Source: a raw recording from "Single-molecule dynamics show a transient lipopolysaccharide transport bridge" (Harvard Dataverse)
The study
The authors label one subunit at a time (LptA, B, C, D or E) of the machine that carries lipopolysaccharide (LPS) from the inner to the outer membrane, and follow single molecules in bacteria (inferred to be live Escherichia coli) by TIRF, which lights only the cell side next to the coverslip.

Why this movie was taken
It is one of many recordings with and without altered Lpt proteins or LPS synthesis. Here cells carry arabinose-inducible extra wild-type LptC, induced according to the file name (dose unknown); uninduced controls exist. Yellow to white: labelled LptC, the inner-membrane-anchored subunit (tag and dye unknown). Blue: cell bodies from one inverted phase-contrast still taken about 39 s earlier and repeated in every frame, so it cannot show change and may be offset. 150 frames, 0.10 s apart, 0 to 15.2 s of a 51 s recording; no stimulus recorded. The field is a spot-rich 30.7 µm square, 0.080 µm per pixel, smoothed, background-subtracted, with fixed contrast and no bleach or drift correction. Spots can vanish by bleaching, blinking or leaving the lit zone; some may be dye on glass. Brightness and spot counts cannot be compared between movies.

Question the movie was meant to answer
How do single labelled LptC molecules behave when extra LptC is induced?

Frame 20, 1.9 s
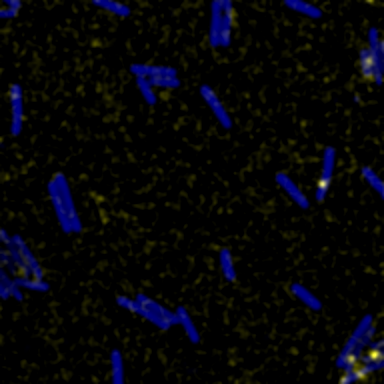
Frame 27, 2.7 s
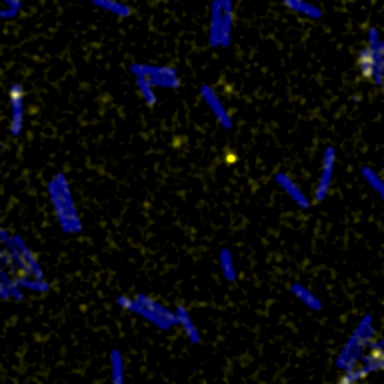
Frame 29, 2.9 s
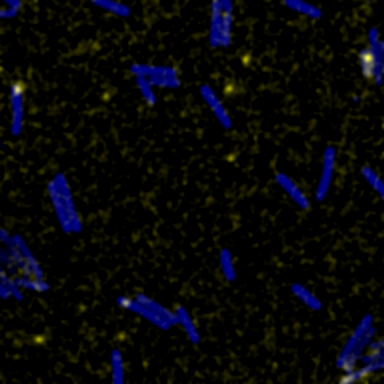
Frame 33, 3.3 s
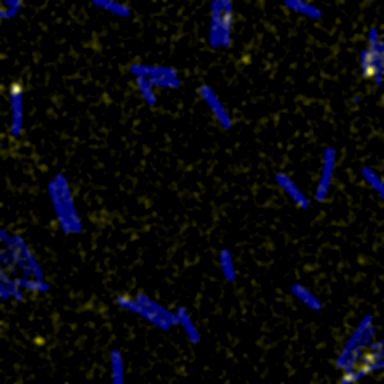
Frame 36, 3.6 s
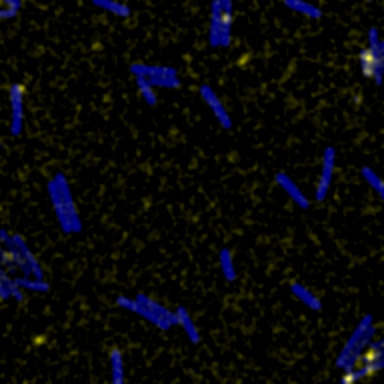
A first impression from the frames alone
Labelled LptC keeps reappearing in one part of each cell while the rest of that cell stays dark. Seen: in the left-edge rod, every clear LptC spot in the sheets (about 2.1-3.6, 5.6-6.4 and 9.9-14.3 s) lies in the same half. In the curved rod, a spot at 1.7-2.6 s and another at 14.5-15.2 s lie in the same end quarter, about 12 s apart; the notes did not link them. The isolated rod above the centre uses one third from 7.7 s on. Known: a free single-helix inner-membrane protein should explore a short rod within seconds, so independent molecules should light up along the whole cell. Inference: LptC may be kept in long-lived membrane territories, such as local groups of transporters or bridges, that individual molecules move within but seldom leave. One blinking dye per cell or a tilted cell touching the glass at one end would look the same.

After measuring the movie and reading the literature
Flickering single molecules suffice; no membrane territories needed
In two of three rods examined closely, glowing LptC dots came back in the same part of the cell more than independent random dots would, but one or a few flickering molecules wandering at their measured speed would do this in 15 seconds, and in all eight cells with many dots the dots spread along the cell.

What cannot be settled comes first. The needed controls (full 51 s recording, fixed cells for blinking, a membrane dye for glass contact, a second colour) are not available. So the cause of the dark gaps and the contact of each cell with the glass are untested.

Seen: in the left-edge rod all 69 clear LptC localisations lie in one half of a 3.8 µm cell. In the isolated rod the restriction holds only after the spot has walked in from beyond the middle. In the curved rod two end-quarter visits are real, but a dimmer spot appears in the opposite half between them. The return to one place is more than independent random appearances would give in 2 of 3 rods. The first reader was right about that.

Independence is the wrong comparison. Kymographs show a slowly wandering line with gaps. In the left, isolated and upper-right rods, jumps across 16 gaps fit one diffusing molecule better than random new ones; in the curved rod, with 4 gaps, they do not. At the measured 0.10-0.15 µm²/s, exploring such a rod takes about 10 s, not a few (inference). Simulated free molecules at the same frames stayed within the observed range in 46-50% of runs in three rods, and for the left rod in 32-87% across a fourfold choice of diffusion coefficient. One-half confinement there happens about one time in four.

The other movies ask whether the pattern survives more molecules. Among 13 outlined cells in three movies, none was individually clustered. All 8 with six or more bursts covered at least 80% of the axis; the 5 with fewer lean towards clustering together (P 0.06), as short samples of few molecules would. Burst separation rises with waiting time to the random value, but the intervals overlap. Most of the eight busy cells touch neighbours whose spots may leak into the strip. One well-isolated rod (other4, 12 bursts) also covers its whole length. Some busy cells used their thirds unevenly, for instance 68% in one.

Could processing produce it? Projecting the lit underside on one axis hides travel round the cell and so makes gaps. The 15 s excerpt, the spot-rich crop and choosing cells afterwards favour apparent restriction. Background subtraction weakens the tilt test.

The nearest paper opened holds that E. coli inner-membrane proteins generally diffuse throughout the cell unless tied to outer-membrane islands. The source paper could not be opened. Verdict: ordinary diffusion of sparse, intermittently visible molecules, about 85% likely; territories remain possible in one cell.

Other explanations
Lasting LptC territories. For: 2 of 3 rods cluster against independent bursts. Against: free diffusion gives the same range; no clear plateau in the left rod over 1 s; 0 of 13 other cells clustered individually. A territory as wide as 1.9 µm in the left rod alone cannot be excluded. ~5%. 
Cell tilted, touching the glass at one end. For: would look the same in the left rod; no membrane dye exists to test it. Against: dark-frame background is even across thirds (left 6.3, 6.5, 6.3) but barely above field background 5.1, so weak; isolated and curved rods show spots in both halves. ~5%. 
Repeated re-binding or bridge capture: needs nearly immobile spots; the left-rod spot moves at 0.13 µm²/s. Slow tracks (<0.01 µm²/s) are 5-25% by movie but include dye on glass. ~3%. 
Noise, outline offset or selection alone: cannot produce the left-rod line of spots, but post hoc choice inflates its significance. ~2%.

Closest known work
Nearest opened: PMC5852019 (passages). Same: E. coli single-molecule TIRF of inner-membrane proteins, stated to diffuse generally throughout the cell, and TolA confined when a colicin links it to outer-membrane islands. Differs: not Lpt, and confinement follows a stimulus. Nothing is left as new beyond LptC behaving in the expected way here. 
PMC11898776 (passages): LPS delivery along the cylinder and septum but not old poles; LptD all round. Differs: bulk labelling during growth, no single LptC. 
PMC5147803 (passages): TonB confined within ~0.27 µm radius; other protein, far smaller scale; it does show confined inner-membrane proteins exist. 
PMC6120080 (passages): B. subtilis mobile and immobile populations, microdomains; other organism. 
PMC10842706: source paper, not openable.

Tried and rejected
Threshold 60 gave false jumps and inflated MSD; amplitude >90 used instead. Automatic selection found only three active isolated rods, so axes were drawn by hand from projections and the choice was not blind. The upper triple-cell simulation is invalid (observed range exceeds allowed length). Curved-rod D (0.30) rests on 23 localisations; the gap test there used 0.133 instead. The tracker gave no long tracks in other3 although it finds 17-20 peaks per frame: unexplained failure, no mobility claim from it. Not possible here: full 51 s recording, fixed-cell blinking control, membrane dye, second colour.

